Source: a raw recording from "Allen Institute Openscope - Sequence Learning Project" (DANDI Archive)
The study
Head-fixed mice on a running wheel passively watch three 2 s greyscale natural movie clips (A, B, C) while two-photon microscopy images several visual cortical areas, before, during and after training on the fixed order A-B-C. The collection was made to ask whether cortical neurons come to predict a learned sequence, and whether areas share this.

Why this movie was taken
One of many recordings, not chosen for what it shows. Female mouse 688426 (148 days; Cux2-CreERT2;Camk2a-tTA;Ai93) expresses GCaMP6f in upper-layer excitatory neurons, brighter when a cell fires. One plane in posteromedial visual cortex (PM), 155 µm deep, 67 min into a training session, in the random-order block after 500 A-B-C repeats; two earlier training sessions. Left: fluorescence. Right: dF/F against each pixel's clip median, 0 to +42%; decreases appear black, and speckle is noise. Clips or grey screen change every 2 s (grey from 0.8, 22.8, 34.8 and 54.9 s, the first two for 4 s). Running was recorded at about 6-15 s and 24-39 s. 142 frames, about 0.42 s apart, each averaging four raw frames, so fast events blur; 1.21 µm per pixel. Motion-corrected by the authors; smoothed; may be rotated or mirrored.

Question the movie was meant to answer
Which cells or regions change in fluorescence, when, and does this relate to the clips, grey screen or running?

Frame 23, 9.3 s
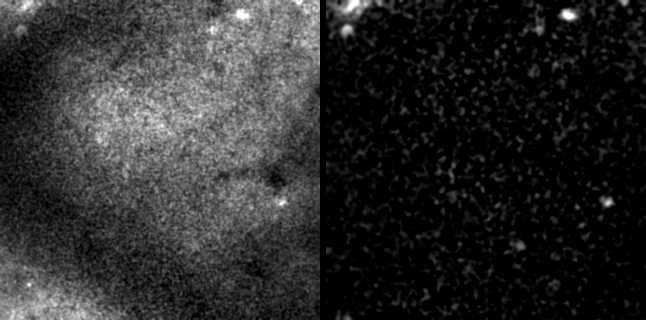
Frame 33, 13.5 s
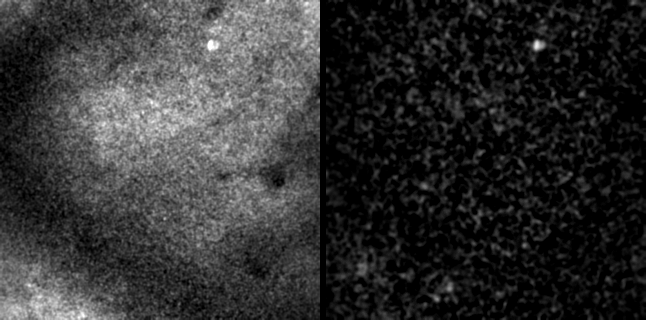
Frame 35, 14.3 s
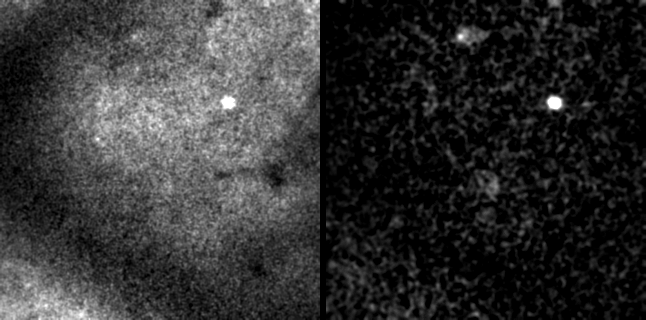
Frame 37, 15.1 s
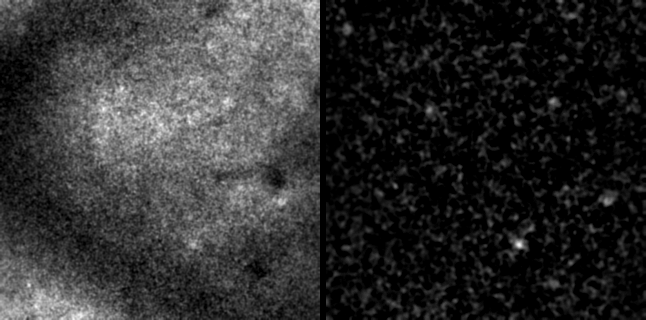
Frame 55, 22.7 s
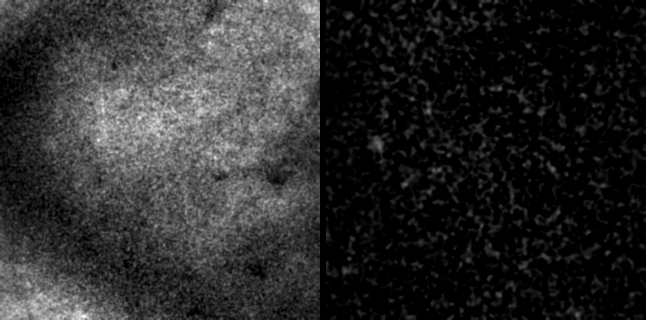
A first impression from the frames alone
The clip B ensemble is broad after C (unexpected order) and shrinks to one cell after A (learned order). Seen: all four showings of B after C recruited several members of this group; all three after A gave mainly the vessel-side cell, falling from strong (39.5 s) to half (45.4 s) to weak (51.3 s). The notes attributed the narrowing to rest or adaptation. Running ended near the start of two showings, at 14.8 s (after C) and 38.8 s (after A), yet the companions fired in the first at 15.6-16.0 s and stayed at or near their medians in the second. Inference: suppression of a predicted clip, or extra drive to an unpredicted one, fits as well as running. Adaptation from the immediately preceding clip's content is another option, and there is only one roughly matched pair.

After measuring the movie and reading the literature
Clip B cells drop out; cause unresolved
In one minute of imaging, a group of mouse visual-cortex cells answered a movie clip in all four early showings but mostly not in the last three, and because both the preceding clip and the mouse's running changed at the same moment, the recording cannot say which caused it.

What cannot be decided comes first. The test this finding needs, clip B after C at settled rest and after A in sustained running, is absent from this minute. All four C>B showings fall during or at the end of running and all three A>B come as it stops or later. Cause is therefore inferred, not seen.

What is seen is solid for this field. Three companions of the vessel-side PM neuron exceed their null in 12 of 12 cell-showings after C and in 1 of 9 after A; the vessel-side cell falls .41, .23, .16. B cells selected only in a movie three days earlier show the same drop, 4,4,4,4 then 2,1,2 of 6. But 'one cell' is too strong: a cell at the left edge answers mainly B after A, and a late-B cell does not shrink. Projection, averaging and display are unlikely sources: the plane is steady, images match across states, nothing is duplicated, and averaging four frames treats all showings alike. The choice of a 59 s excerpt does create the confound.

For a state account: clip C, with mixed predecessors, recruits 8, 6, 5, 9 of 10 cells in running and 3, 3, 2 at rest, the learned order included (9 running, 3 rest). The upper-left cell, silent after A here, fired in 6 of 10 A>B at rest during first-session training. V1 at constant rest shows no narrowing after A.

Against it: held-out selection leaves clip C less clean (6/7, 2/6, 5/7, 6/6 against 2/7, 3/7, 2/7), and C cells selected independently show no rest loss (3,0,2,2 running; 3,2,2 of 4 rest), although that selection favours cells active at rest. Clip A is not clearly state-dependent: two rest showings have 4 of 6 active, like running. The one A>B showing near running in the earlier movie recruited only 2 of 6 B cells, with upper-left and second-right cells silent. And breadth varies widely with order constant in another PM mouse, 2-10 of 14.

My commitment: state about 45%, time or fatigue 15%, expectation 15%, low-level adaptation 15%, chance 8%, optics 2%. The reader's caution that expectation fits is fair, but nothing shown here establishes it. Known work covers both sides: state changes that mimic drift in movie responses (PMC9481246), locomotion engaging more PM cells (PMC12796763), and no significant substitution error after sequence training in V1 (PMC10849505). No paper of this dataset was found; the record gives no result. The full random block, with finer running and pupil, would settle it.

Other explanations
Expectation/predecessor effect, about 15%. For: 4 versus 3 showings split cleanly; independently selected B cells drop while C cells chosen likewise do not; the running A>B showing was not broad. Against: upper-left cell in 6 of 10 A>B in session 1; its 0 of 3 in the main clip is compatible with the same rate (hypergeometric P about 0.12, my arithmetic); clip C shows no predecessor effect within state; V1 at constant rest: A>B .21 active, C>B .21, .43, .14. Not excluded: an effect that grows with training, since the control is repeats 166-176 of session 1. The 14.8 versus 38.8 s pair is not matched: mean speed 26 versus 9 cm/s in the bin just before.
Low-level adaptation to the preceding clip's content, about 15%: same evidence; inseparable from expectation here; could also explain the edge cell that prefers A>B.
Chance in sparse, variable responses, about 8%: in another PM mouse with constant order and no recorded running, B breadth ranged 2-10 of 14; in the same-mouse PM movie 2-5 of 6.
Z-drift, motion, bleaching or display, about 2%: a check argues against, and other clips still evoke large responses late (258,9: .42 at 44.2 s).

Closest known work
Nearest: PMC9481246 (opened, passages): pupil/running state changes lower similarity of responses to repeats of a natural movie and can pass for drift; V1-focused, no trained sequence.
PMC12796763 (opened, passages): locomotion raises the share of speed-tuned PM cells from 25% to 39%; Neuropixels, dot fields.
PMC10849505 (opened, passages): V1 L2/3 after ABCD grating training; no significant prediction error to substitutions, sparser responses; closest test of the expectation rival, other area and stimuli.
PMC8397750 (opened, passages): episodic V1 movie responses with gain unstable over weeks.
PMC9981605 (abstract only): expectation violation raises V1 gain, in favour of the rival. PMC5030095 (abstract only): locomotion raises V1 responses.
Left as new: only one PM example with trained clips, cause undetermined.

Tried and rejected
Optical causes. Large predecessor effect in other areas: AM .22, .22, .78, .11 after A against .44 for one C>B; LM .17, .17 after A, 0.00 for one C>B, .92 and 0.00 for two B>B; small and selected on the same showings. My first claim that clip C cleanly shows state gating was narrowed after held-out and independent selection. A regression on running was not run: seven B showings, 3 s speed bins.

